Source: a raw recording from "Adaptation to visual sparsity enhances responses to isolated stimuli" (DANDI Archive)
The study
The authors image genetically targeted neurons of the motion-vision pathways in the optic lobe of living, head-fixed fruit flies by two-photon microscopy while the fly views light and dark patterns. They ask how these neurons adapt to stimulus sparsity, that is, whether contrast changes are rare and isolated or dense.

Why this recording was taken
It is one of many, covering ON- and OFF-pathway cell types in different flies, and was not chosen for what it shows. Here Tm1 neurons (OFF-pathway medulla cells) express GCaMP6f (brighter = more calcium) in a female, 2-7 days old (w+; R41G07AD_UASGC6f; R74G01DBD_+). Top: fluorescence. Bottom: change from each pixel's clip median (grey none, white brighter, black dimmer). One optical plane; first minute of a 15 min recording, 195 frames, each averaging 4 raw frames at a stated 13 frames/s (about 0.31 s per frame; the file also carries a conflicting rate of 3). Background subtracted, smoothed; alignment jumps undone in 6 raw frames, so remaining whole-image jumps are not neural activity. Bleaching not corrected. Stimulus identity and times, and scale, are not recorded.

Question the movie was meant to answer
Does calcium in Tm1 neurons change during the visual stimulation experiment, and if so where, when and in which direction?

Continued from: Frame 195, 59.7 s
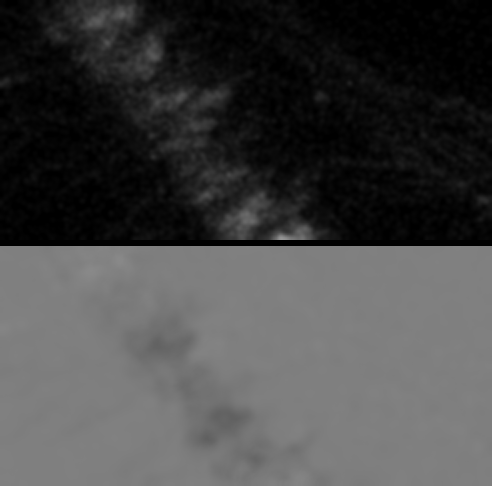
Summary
Tm1 neurons, one per visual column, receive L2 input in the medulla and pass OFF signals to T5; this is known from other work. GCaMP6f here shows their calcium switching between shared, local and travelling patterns. At 0.0 s one arbor and its neurite were high while most of the band was low. From about 4.6 to 16.9 s the band pulsed roughly every 2 s. The beat then stopped, and most columns stayed low from 17.5 to 20.9 s while a few at one end rose. After a further low of about three seconds, excitation travelled along the band at 27.1–28.0 s. Scattered, local rises followed. Two waves ran the opposite way, at 37.8–38.8 and 45.8–47.1 s, the second weakening at its end, with denser local activity between and after them. A fourth, at 55.4–56.6 s, ran in the same direction as the first. Most columns were low again by 58.2 s. Moving dark edges or bars probably caused the waves. Arbors and neurites often rose together, suggesting calcium increases through whole cells.

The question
Yes, Tm1 calcium changes during the recording, in both directions relative to each pixel's median. Increases are the larger changes, up to three or four times the median above it in the waves, and occur in arbors, neighbouring short processes and neurites. They are shared and rhythmic at 4.6–16.9 s, local at 0.0, 18.8 and 33.8 s, and ordered along the band in the four waves. Decreases reach little more than half of the median, span much of the band at 17.5–20.9, 26.8 and 59.7 s, and settle near a common floor, so they probably mark unexcited cells. Focus and tissue shifts may exaggerate some changes, but poorly explain ordered waves. Stimulus times are missing, but two other Tm1 flies show the same rhythm and the same four waves in the same order of directions, mostly within a second, so much of the change is probably evoked by a shared stimulus sequence. Which stimulus did what, and adaptation to sparsity, cannot be tested here.

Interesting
First, Tm1 excitation crosses the band in both directions, in 0.7–1.1 s per crossing. The order is well supported, and its recurrence in other flies favours a moving stimulus over internal activity; absolute speed depends on the disputed frame rate. Aligning responses to stimulus records and mapping receptive fields would test this, as would recording in darkness.

Second, columns lie below median while others are strongly excited (46.2, 55.4 s), but no lower than when the band is quiet. Rest therefore explains the dips, and confidence in surround inhibition is low. Small dark spots shown inside and outside mapped receptive fields, with a dark-adapted baseline and GABA receptor knockdown in Tm1, could separate these.

Third, one arbor and its neurite were bright at 0.0 s and mostly cleared by 1.2 s. That place rose again at 4.3 s and in the waves, so an ordinary, visually responsive Tm1 is likelier than a damaged or off-target cell. Repeated trials, single-cell labelling and a calcium-insensitive marker would show whether the first event was evoked, spontaneous or focus-related.

